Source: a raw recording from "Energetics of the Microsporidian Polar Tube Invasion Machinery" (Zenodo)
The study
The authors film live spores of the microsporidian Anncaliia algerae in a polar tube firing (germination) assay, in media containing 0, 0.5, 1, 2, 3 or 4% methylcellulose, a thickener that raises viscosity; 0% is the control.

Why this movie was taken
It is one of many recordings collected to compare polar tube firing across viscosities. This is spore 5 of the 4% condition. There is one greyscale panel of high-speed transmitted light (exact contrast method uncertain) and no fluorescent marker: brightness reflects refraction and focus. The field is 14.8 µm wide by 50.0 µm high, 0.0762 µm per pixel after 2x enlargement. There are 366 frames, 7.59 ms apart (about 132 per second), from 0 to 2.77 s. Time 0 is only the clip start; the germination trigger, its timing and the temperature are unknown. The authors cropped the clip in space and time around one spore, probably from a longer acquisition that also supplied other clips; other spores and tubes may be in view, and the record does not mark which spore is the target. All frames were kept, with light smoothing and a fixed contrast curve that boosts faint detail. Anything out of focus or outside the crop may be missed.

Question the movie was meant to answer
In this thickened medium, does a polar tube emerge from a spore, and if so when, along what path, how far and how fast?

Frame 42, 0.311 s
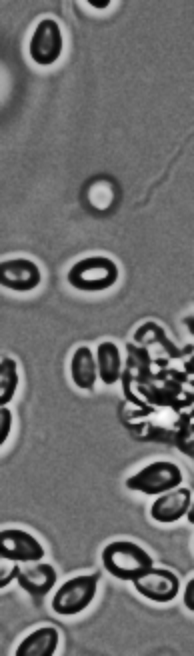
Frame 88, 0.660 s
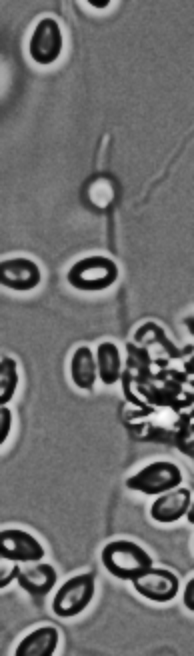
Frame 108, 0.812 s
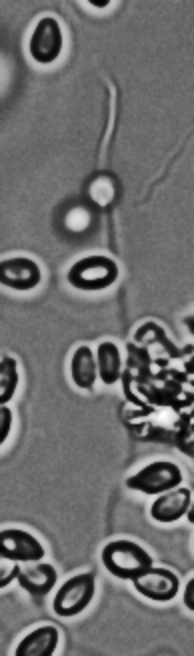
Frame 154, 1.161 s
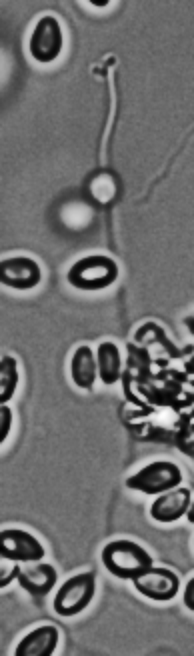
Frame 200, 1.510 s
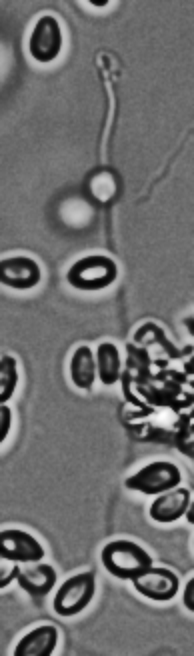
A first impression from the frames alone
The firing spore stays recoiled for over 2 s, then returns most of the way to its starting position as its tube empties. Seen: the spore recoils from about 0.28 s, by up to about 0.9 µm at 0.342 s. It then stays displaced through the fast run, the slow creep and the first droplet growth. From about 2.71 s to the last frame it moves about 0.65 µm back toward its tube, close to its pre-firing position against the neighbour. The neighbours share only a slow drift. A spore pushed through a purely viscous fluid would not return, and an elastic medium alone would not obviously hold for 2.4 s and then release in about 60 ms, just as the tube fades. Inference: the cargo-filled, pressurised tube may act as a strut holding the spore back, until emptying removes the stiffness or shortens the tube. The timing links spore position to the mechanical state of the tube. Recoil was described in the notes, but its near reversal was not.

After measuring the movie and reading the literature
Emptying polar tube tugs its spore forward
As the parasite's cargo leaves the far end of its fired tube, the tube tightens and the spore shell is usually dragged towards it (4 of 5 emptying tubes looked at); in this movie that tug carries the recoiled spore back past its old place rather than returning it there.

What speaks against the finding comes first. The spore does not return to its place, it does not hold steady for two seconds, and in one of four other movies with an emptying tube the spore does not move at all. There is no 0% control among the movies opened, and force was not measured.

A firing Anncaliia spore is kicked back as its tube starts to emerge. Here the kick reaches 0.78 µm at 0.342 s after drift correction, with rotation, and it pushes the neighbour at its tip. It then creeps forward, leaving 0.41 µm at 2.69 s. In the last ten frames it travels about 0.5 µm towards its tube while the tube fades and the distal droplet grows. Speed is still rising in the last frame, one axis has overshot, and orientation moves further from the original. The clip's excerpt ends while the spore is near its start; that cut produced the impression of reversal. Focus and brightness elsewhere are steady.

The distal elbow moves 0.46 µm towards the spore in the same frames, while a neighbouring object stays still. Ends that converge while a bent tube straightens imply a shorter visible tube (inference).

Other movies settle the direction. Towing occurs in three of four other emptying tubes: the 2% spore with its hook coming to meet it, 4% spore 3 by 1.7 µm, and 4% spore 6, distance uncertain. With the main movie that is four of five. None of the three other towed spores returns to its start. The fifth movie stops too soon.

Length could be traced in one complete spore-to-elbow segment, in the 1% movie. It falls from 44.81 to 43.89 µm, 2.1%, mostly within about 0.11 s, beginning just before strong fading. Artificial fading leaves the measurement at 44.82. Its spore shifts only 0.02-0.03 µm, so shortening alone does not guarantee towing; attachment might explain this but was not tested. All lengths are two-dimensional projections, so tilt remains possible, as does drawing of tube into the spore or past the elbow.

The nearest paper I opened, PMC7526891, reports 3% shortening in this species three seconds after ejection; PMC10931468 describes a shortening phase in Vairimorpha. Passages read in the source paper mention neither. What remains is the timing at frame resolution and the tow of the spore: a mechanical consequence of known behaviour. Contraction of the wall, and a role for cargo in keeping the tube extended, are inferred.

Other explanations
(1) Strut: filled tube holds spore back, and loss of stiffness lets neighbours or elastic gel push it home (about 5% as main driver). For: coincides with emptying; tube is wavy before, straight after. Against: 3 of 3 other towed spores run far past their start; distal end moves in; rotation continues. Filling could still keep the tube extended, so the first reader's alternative, shortening of the tube, survives. (2) Elastic methylcellulose recovery: may explain the slow decay from 0.78 to 0.41 µm; unlike the late move, which accelerates and overshoots (about 2%). (3) Tube drawn back into the spore, or slid through the distal elbow, rather than contracting: NOT excluded; it would also shorten the visible arc and pull the spore. A form of the favoured pull. (4) Out-of-plane tilt: not excluded for arc length; it cannot easily explain spores translating while their neighbours do not (about 2%). (5) Drift, focus, splice or fading artefact: focus metrics constant in the main movie, fade control negative in the 1% movie, no jump in frame differences except at the moving end (under 2%); focus does change in 4% spore 6. (6) Centroid shift from changing spore contents: area 1157 to 1180 px, outline visibly moves (under 2%).

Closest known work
Nearest: PMC7526891 (opened, passages): tube length at full extension versus 3 s after ejection; shortening 24% in E. hellem, 3% in A. algerae, 5% in E. intestinalis; in E. hellem distributed along the tube; cites an earlier A. algerae report. Same: species, event, size (2-3% here). Differs: endpoint lengths. Left as new: frame-resolved onset within about 0.1 s during cargo exit, and the spore being towed. PMC10931468 (opened, passages): V. necatrix tube elongates, holds, then shortens after cargo emerges; wall stretches around cargo and contracts. Same: order and proposed mechanism. Differs: species, no spore tow in passages read. PMC10942582 (opened, passages): source paper, not treated. PMC7040029 and PMC10381864 (opened, passages): PTP1 elasticity only. Searches in checks gave no report of spore towing, judged from titles and openings.

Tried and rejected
Phase-correlation tracking failed on a library argument, replaced in a check. Ridge trace of the 2% tube broke after fading (spikes near 3.8 µm). Minimal-path trace of that tube used fixed end columns, so shows loss of waviness (0.14 to about 0.02 µm excess), not shortening. Hook matches after frame 176 were rejected (correlation under 0.45). Three earlier traces of the 1% tube were discarded: checks started from a wrong spore position, giving excess noise and no shortening; a check locked onto the spore halo and read an apparent lengthening from 44.8 to 46.2 µm. A check barred offsets impossible near the spore; the arc excluding the first 35 px shortens equally (38.16 to 37.31 µm). The 0.04 µm shift of the 1% spore in a check was replaced by template tracking (0.02-0.03 µm). Distance in 4% spore 6 is not quoted as exact: focus changes, tracking jumps, segmentation lost the spore. In the 2% movie the two neighbours disagree, as one drifts; the tow rests on the distant spore moving 1 px or less in x.

